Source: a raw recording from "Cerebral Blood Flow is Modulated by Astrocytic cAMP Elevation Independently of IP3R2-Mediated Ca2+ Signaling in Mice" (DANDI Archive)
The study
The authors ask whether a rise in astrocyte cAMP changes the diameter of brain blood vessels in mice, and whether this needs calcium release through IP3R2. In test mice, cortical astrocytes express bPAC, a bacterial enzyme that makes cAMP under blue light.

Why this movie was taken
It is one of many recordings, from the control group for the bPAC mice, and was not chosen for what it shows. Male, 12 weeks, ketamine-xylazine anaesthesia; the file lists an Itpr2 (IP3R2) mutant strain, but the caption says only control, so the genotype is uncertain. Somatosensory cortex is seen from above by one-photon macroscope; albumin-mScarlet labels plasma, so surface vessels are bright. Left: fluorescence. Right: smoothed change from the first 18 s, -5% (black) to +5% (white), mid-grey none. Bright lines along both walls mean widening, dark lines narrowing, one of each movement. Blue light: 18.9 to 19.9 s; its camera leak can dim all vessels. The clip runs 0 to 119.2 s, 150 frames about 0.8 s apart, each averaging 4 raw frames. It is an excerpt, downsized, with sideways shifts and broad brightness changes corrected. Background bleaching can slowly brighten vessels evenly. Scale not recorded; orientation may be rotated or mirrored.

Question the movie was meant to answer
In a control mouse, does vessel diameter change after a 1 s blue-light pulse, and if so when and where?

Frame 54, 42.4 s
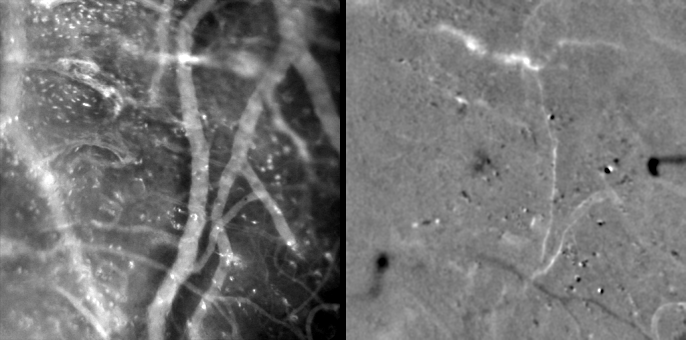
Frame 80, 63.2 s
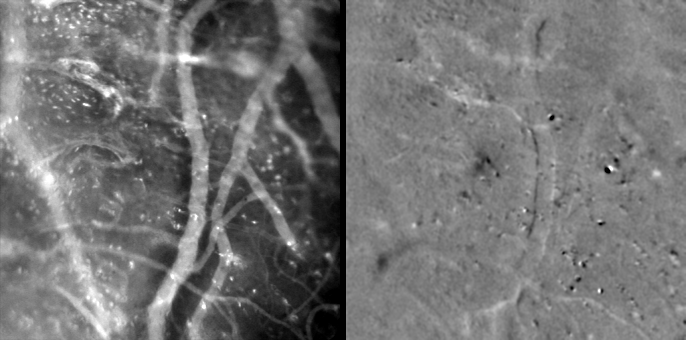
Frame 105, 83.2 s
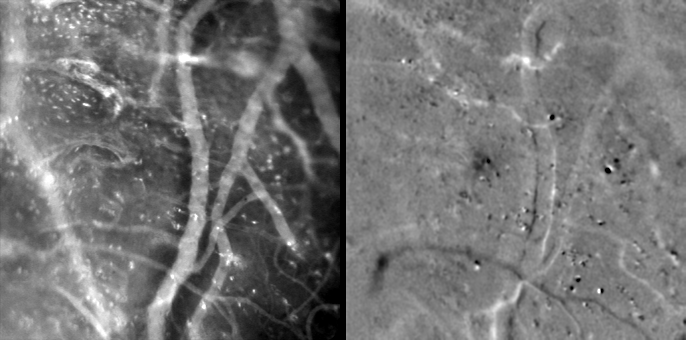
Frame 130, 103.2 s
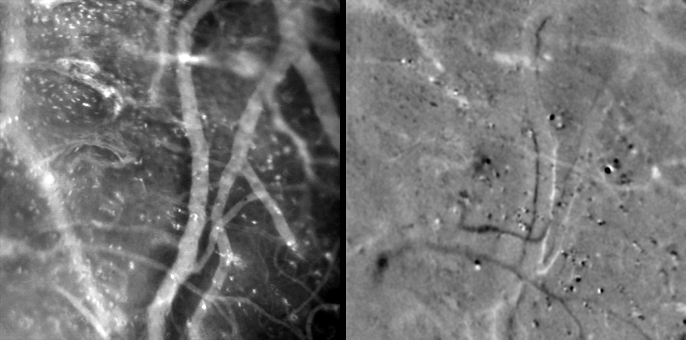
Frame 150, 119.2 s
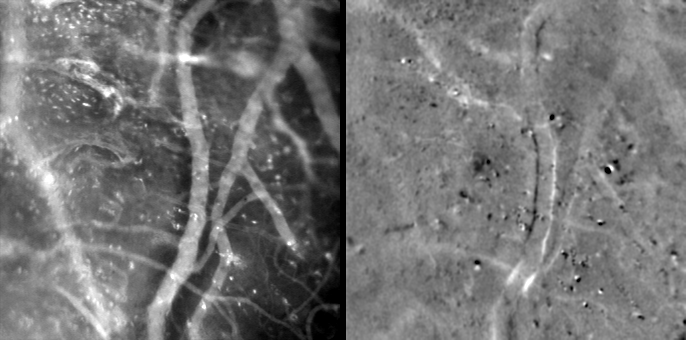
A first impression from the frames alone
Abrupt local widening at both walls as the clip ends. Seen: at 119.2 s short bright streaks lie along both walls over a short stretch, a pattern absent from the other sheet frames. The notes measured nearly 5% widening at 117.6 s and about 8% at 119.2 s, against a previous local maximum near 2.5%. Inference: local distension, smooth-muscle relaxation or a pressure change at the junction. Plasma-rich blood hugging both walls could imitate it. It comes about 98 s after the pulse and is local, so a light response is unlikely. Its peak and recovery are not seen.

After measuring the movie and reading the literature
A short stretch of brain vessel suddenly bulges
In the last three seconds of a recording from one anaesthetised mouse, a stretch of surface brain vessel about as long as it is wide appeared to widen by about 8 to 11% on both sides while the vessel beyond it barely changed, and one of four other recordings showed a similar short bulge that faded and came back; the cause is untested.

What cannot be tested comes first: the vessel wall is unlabelled, the vessel type is unknown and the clip ends before recovery, so the cause is open.

What is seen: fluorescent plasma fills the vessel, and its edge marks the lumen. In the last four frames the lower trunk widens over about one vessel width, centred where a thin branch crosses or joins it. Starting at 116.8 s, its central width goes 0.2, 2.3, 6.3, 8.5, 8.8% over frames 146-150, with +11% at the narrowest point; the earlier maximum was 3.7%. Each wall moves out by 0.6 to 0.9 px. It is the only such event among 464 positions searched, and artificial bulges elsewhere in the movie were recovered. The first reader's observation is right.

Could processing have made it? Each frame averages four raw frames, which could blur a fast change but not create one that holds over three frames. Background division is broad and cannot move two edges over 18 px. Sideways correction moves everything together; shift and sharpness show no jump. The event lies at the excerpt's end, but the final frames have normal noise, and no other vessel widens then. Excerpting does hide the peak and recovery.

Is the wall moving, or is plasma hugging it? Flicker in the branch and lumen does not predict the width. A model of a brighter rim in a still wall fails on the right wall at 38-42 px, where the faint foot moves most, but fits fairly well at 24-28 px on the right and at some positions in the second mouse. I therefore put real wall movement at about 75%.

Does it repeat? In 1 of 4 other movies, from another control mouse, a 12.7 px trunk bulges by 8 to 10%, fades to about 2% and bulges again, with the stretches 14 px away within 2.2%. It is smaller, partly stays raised, and its walls covary only moderately. The movie with the same subject id shows none.

Best account (inference, about 50%): a short ring of wall cells relaxing at a waist. Local smooth-muscle action on mouse pial arterioles is known (PMC9481242), as are contractile rings on much smaller branches. If this is a vein, passive release of a pinch is more likely. Light is unlikely in this movie, 98 s after the pulse; in the second mouse the first bulge came about 13 s after it, so light is not excluded there.

The source paper was not found; the record mentions nothing similar. New here is only a spontaneous focal widening on a large surface vessel, in 2 of 5 movies, cause unproven.

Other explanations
1. Plasma-rich layer on a still wall (about 22%). For: strong streaming here; left branch and lumen stream flicker in opposite phase (r=-0.68). I ran a model of a brighter rim inside a still wall, which predicts larger shift at higher brightness levels. It fits reasonably up to the 65% level at main 24 R and 28 R and at several rec_16130202 positions (4 R, 8 L): these speak against my reading. Against it: on the right wall at main 38, 40 and 42 px the shift is largest at the foot (0.96, 0.94, 0.75 px at 20%; rim predicts 0.61, 0.52, 0.39) and smallest at 80% (0.52, 0.47, 0.37; rim predicts 1.25, 1.01, 0.74 for a 2 px rim). Earlier bright-stream frames had no widening. Falling shift with level is also not a pure rigid shift.
2. Passive release of a pinch at the crossing, or a pressure change (about 20%). For: centred on the crossing and the waist; would suit a vein. Against: crossing branch does not move; pressure alone should widen the rest of the trunk.
3. Plasma leak outside the wall (<3%): symmetric, sharp-edged.
4. Drift, focus, processing or excerpting (<3%): see full report.
5. Light response (about 5-7%). Main event is 98 s after the pulse. Against my reading: in rec_16130202 the first bulge comes about 13 s after the pulse, and its maximum before frame 34 was 3.1%; blue light can itself raise blood flow under ketamine-xylazine (discussed in PMC10487464). Its recurrences to the end of the clip and its focal place argue against, but with one pulse per movie this cannot be settled.

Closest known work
Nearest paper opened: PMC9481242 (passages): optogenetic constriction of mouse pial arterioles stays within tens of microns of the stimulated spot. Same: short independent segments of a surface vessel. Differs: evoked constriction, identified arterioles, two-photon. Left as new: a spontaneous focal widening on a trunk at a branch or crossing, in 2 of 5 movies.
PMC6971292 (opened, passages): precapillary sphincters, contractile rings at penetrating-arteriole branch points. Same: focal waist beside a branch. Differs: about 3.4 um wide, on the branch.
PMC12634987 (abstract in search): such sphincters widen about 30% in seconds on stimulation. Same time scale; vessel and stimulus differ.
PMC8294852 (opened, passages): spontaneous smooth-muscle calcium inverse to diameter, about 0.1 Hz. Same: spontaneous calibre change. Differs: rhythmic vasomotion in arterioles; no focal bulge in the passages read.
PMC11931294 (opened, passages): locomotion-linked constriction of large draining veins. Differs: constriction, awake, not a short segment.
PMC10487464 (opened, passages) and PMC9606131 (opened, passages): plasma-label imaging; nothing on focal bulging in the passages read.
Searches for pial crossing compression and focal vein bulging gave nothing matching.

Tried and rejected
- Width predicted from side-branch and lumen brightness: 19% of earlier variance, none of the event.
- Crossing-branch movement: none on the left; on the right of the trunk also within noise. The test of the right limb gave invalid numbers and was dropped.
- Drift, defocus, noise change: none.
- Shift against brightness fit: shift wins on the right wall (R2 0.62-0.97 against 0.30-0.60); on the left wall at 34 px both fit poorly (shift R2 0.27-0.38; at frame 148 brightness fits as well, 0.37).
- Rim-in-still-wall model: rejected at main 38-42 R, not rejected at main 24 R and 28 R or some rec_16130202 positions; some 20% and 80% edge readings there are unreliable.
- Tissue beside the trunk brightens in frame 150 (up to +8.6 left at 28 px, +6.4 right at 34 px), probably from the crossing branch lying there; at 38-42 px, clear of it, only up to about 2.
- Earlier faint right-flank brightenings near frames 54, 90 and 124: at most 3.7% width.
- Clusters in rec_16130148 and rec_16130153: blur, one-sided motion or noise.

